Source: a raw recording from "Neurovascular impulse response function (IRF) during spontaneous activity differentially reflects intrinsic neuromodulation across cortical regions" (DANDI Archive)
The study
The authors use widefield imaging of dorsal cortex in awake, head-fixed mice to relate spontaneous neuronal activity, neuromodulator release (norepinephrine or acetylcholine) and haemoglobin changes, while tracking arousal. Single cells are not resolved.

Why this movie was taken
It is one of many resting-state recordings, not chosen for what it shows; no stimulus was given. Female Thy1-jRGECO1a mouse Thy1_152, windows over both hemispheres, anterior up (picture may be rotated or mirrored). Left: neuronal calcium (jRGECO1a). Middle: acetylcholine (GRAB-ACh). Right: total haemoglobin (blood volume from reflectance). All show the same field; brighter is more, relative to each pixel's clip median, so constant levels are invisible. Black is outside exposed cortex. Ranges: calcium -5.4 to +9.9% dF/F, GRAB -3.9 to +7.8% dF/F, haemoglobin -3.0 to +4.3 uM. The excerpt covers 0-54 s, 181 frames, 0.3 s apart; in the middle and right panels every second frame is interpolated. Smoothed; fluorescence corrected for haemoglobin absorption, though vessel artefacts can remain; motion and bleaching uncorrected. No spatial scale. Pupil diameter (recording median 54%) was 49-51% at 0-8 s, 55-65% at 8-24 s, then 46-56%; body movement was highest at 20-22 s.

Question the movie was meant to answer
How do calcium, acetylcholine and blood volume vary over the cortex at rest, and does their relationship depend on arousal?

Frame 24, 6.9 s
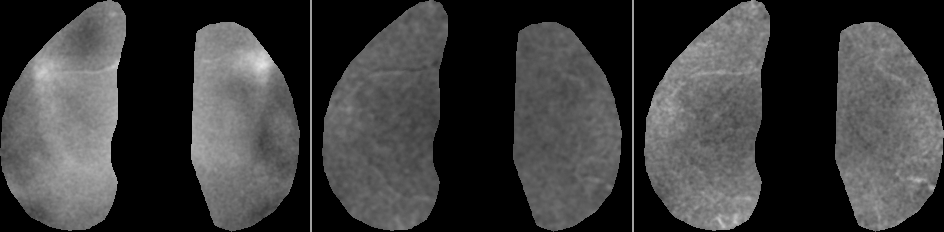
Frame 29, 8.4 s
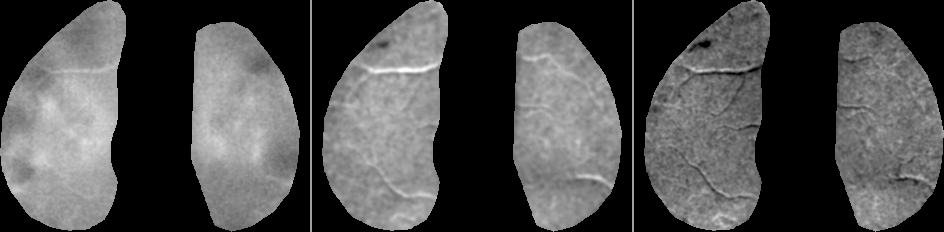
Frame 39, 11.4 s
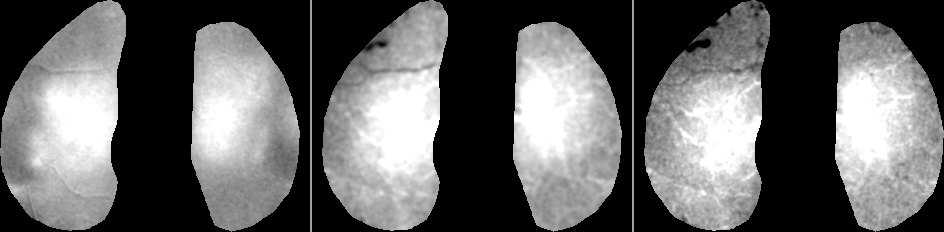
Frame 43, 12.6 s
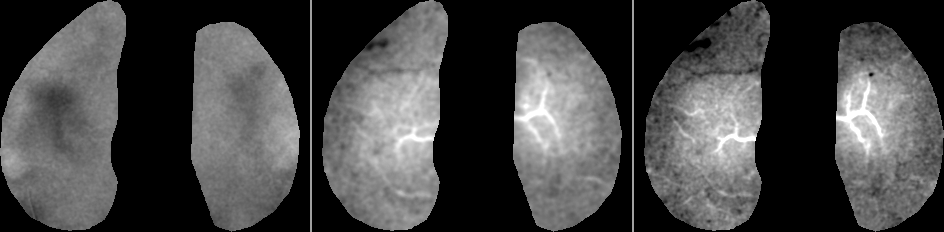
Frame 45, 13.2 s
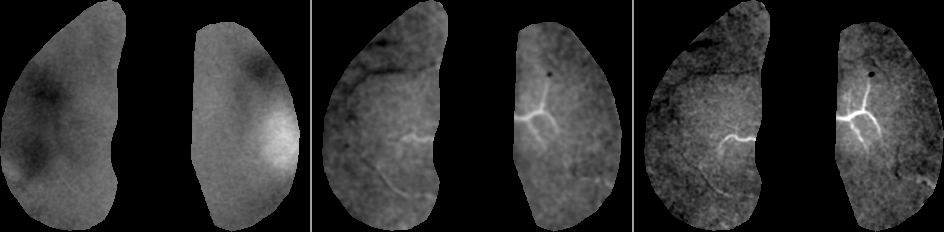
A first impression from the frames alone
One small anterolateral module recurs at the same place as both an isolated focus and an isolated trough. Seen: in the close-up hemisphere, a compact patch is an active focus at 6.9, 23.1, 43.2, 44.7 and 54.0 s. Essentially the same spot is a compact trough at 13.2, 13.8, 27.6 and 52.2 s, and lies within a larger dip at 3.0 s. The mirror site is active with it at 6.9, 23.1, 43.2 and 44.7 s, but the sites also act alone (one side at 18.3 and 32.7 s, the other at 54.0 s). The notes list foci and troughs separately and do not say they share a site. Inference: this is a discrete area that switches between active and silent states, perhaps an orofacial, forelimb or secondary motor module with strong callosal coupling. A fixed site with both signs argues against randomly placed waves. The area identity is a guess.

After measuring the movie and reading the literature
A fixed frontal spot flickers on both sides
In five resting recordings from four mice, a small patch near the front outer edge of each half of the brain surface repeatedly brightened for about half a second at the same place, usually on both sides together, but the matching dark moments were shallow and gave no evidence of a switch between active and silent states.

What speaks against the finding comes first. The first reader's key point was that one anterolateral patch is both a focus and a trough, and so is a module that switches between active and silent states. Against surrogates stationary in space and time, the main movie supports clustering of foci only at the left site (37 against a maximum of 36) and of troughs only at the right (34 against 24). Both signs exceed the limit at 1 of 10 sites in five movies. An earlier, more lenient null had passed all four counts. Troughs do not exceed surrogates that keep the covariance at any of 10 sites, so both signs at one place need no switch.

The place itself is real. Searched without a window, the patch has the highest local calcium variance of its hemisphere at 9 of 10 sites and the second highest at the other, and its position agrees within 2.3 px between clip halves at all 10. In another recording of the same mouse it is within a pixel. All ten named signs are correct at the right-hand site, but the dips are shallow: 1.1 to 1.6 SD, against up to 4.4 SD for a focus. They remain as local dips in unfiltered dF/F.

The two sides are mostly together: in 104 of 130 events the other side is above 1 SD, and in 4 it is flat. In the main movie the left-right correlation, 0.69, is above the median mirror pair (0.57) but not exceptional (90th percentile 0.74). The reader's one-sided event at 18.3 s is bilateral. Mirror symmetry is poor in one mouse.

The better description is brief positive bursts on a low baseline: skew exceeds Gaussian surrogates at 10 of 10 sites, although other variable pixels are skewed too and in one mouse the skew goes when haemoglobin and GRAB are regressed out. The variance peak survives that regression at 10 of 10, and blood volume follows calcium by 0.6 to 2.1 s. A vessel artefact is therefore unlikely, but raw reflectance was not available and haemoglobin also varies strongly at several sites.

Untested are the area's identity (secondary motor or tongue-jaw cortex is a guess), callosal coupling as the cause, and small movements; two-second behaviour bins show no relation. The source paper was not open; its abstract does not mention this. Nearest opened is PMC8514445, where resting motifs already locate cortical areas across mice. What is left as new is a variance rank in these five clips: sound, but ordinary cortical functional organisation.

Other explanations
1. Switching between active and silent states: bimodality coefficient exceeds 0.555 at 2 of 10 sites (0.66, 0.62 in rec_16137731), and there with no sample below -1.5 SD, so skew explains it. Troughs do not exceed the covariance-preserving surrogate range at any of 10 sites. Mean excursion below -1 SD is 0.3-0.7 s. About 4%.
2. Vessel, haemoglobin-correction or window artefact: for it, the left site in the main movie lies at the end of a vessel, haemoglobin SD at the site is high in the other movies (93rd-99th percentile at 5 of 8 sites; 79-81st in the main movie), and removing same-time haemoglobin and GRAB takes 11-60% of the variance. Against it, SD percentile afterwards is still 97-100 at 10 of 10 and haemoglobin lags calcium. Raw reflectance was not available. About 6%.
3. Waves or randomly placed activity with no preferred place: not excluded by focus counts alone in the main movie's right site or in rec_16137750, but hard to reconcile with the same place in two halves, two recordings and four mice. About 5%.
4. Filtering or median subtraction makes the troughs: a band-pass can deepen them, but local dips remain in unfiltered site-minus-ring. Being below the median is by construction about half the time.
5. Orofacial or paw movement drives the bursts: compatible with the best explanation and not testable here.

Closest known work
Nearest opened: PMC8514445, spontaneous cortical motifs from resting widefield GCaMP in 6 mice, used to locate areas. Same: fixed areal positions recoverable from spontaneous activity across mice. Differs: passages read do not compare signs at one frontal site. Left as new: only the per-site variance rank and skew in this dataset.
PMC5328594 (opened in part): bilateral spontaneous motifs in awake and anaesthetised mice, attributed largely to intracortical projections; spike-triggered.
PMC8285666 (opened in part): orofacial cortex transiently suppressed while secondary motor areas including ALM are excited, in a trained lick-delay task. Same region type only if the identity guess is right.
PMC7179949 (opened in part): localized widefield components per atlas region, including MOs and mouth S1.
PMC11177117 (opened in part): widefield system for jRGECO1a, ACh and haemodynamics with two-hemisphere windows; spontaneous trace from atlas-defined right secondary motor cortex.
PMC11136495 (opened in part): two-photon mesoscale imaging with spontaneous behaviour; less close.
Not open, so not tested: PMC6596702, PMC10233288, PMC3928052.

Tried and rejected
First null (stationary in space, white in time) was too lenient. The null with the full space-time spectrum reduced the main movie's support to left foci and right troughs. Its 'best spot anywhere' limit is strict for a site named in advance.
The sites were first chosen inside an anterolateral window; the unrestricted search gave the same places.
GRAB/haemoglobin alignment was about 8 px off for haemoglobin in a check and was corrected with exact mask overlap; a check is not used. A check returned nothing; a check stopped on a rounding error and was rerun as a check.
Not run because the data are absent: atlas registration, jaw/paw video at frame rate, raw reflectance, whole-recording centroids.
Could processing have produced it? Band-pass, clip-median subtraction and excerpting can make or deepen troughs and fix the zero level; the authors' haemoglobin correction could add vessel signal. Neither the filter nor the median would put the peak at the same place in separate recordings and mice. Calcium frames are samples 0.3 s apart and smoothed, so event duration and L-R order are unresolved. Only 54 s per recording was seen.

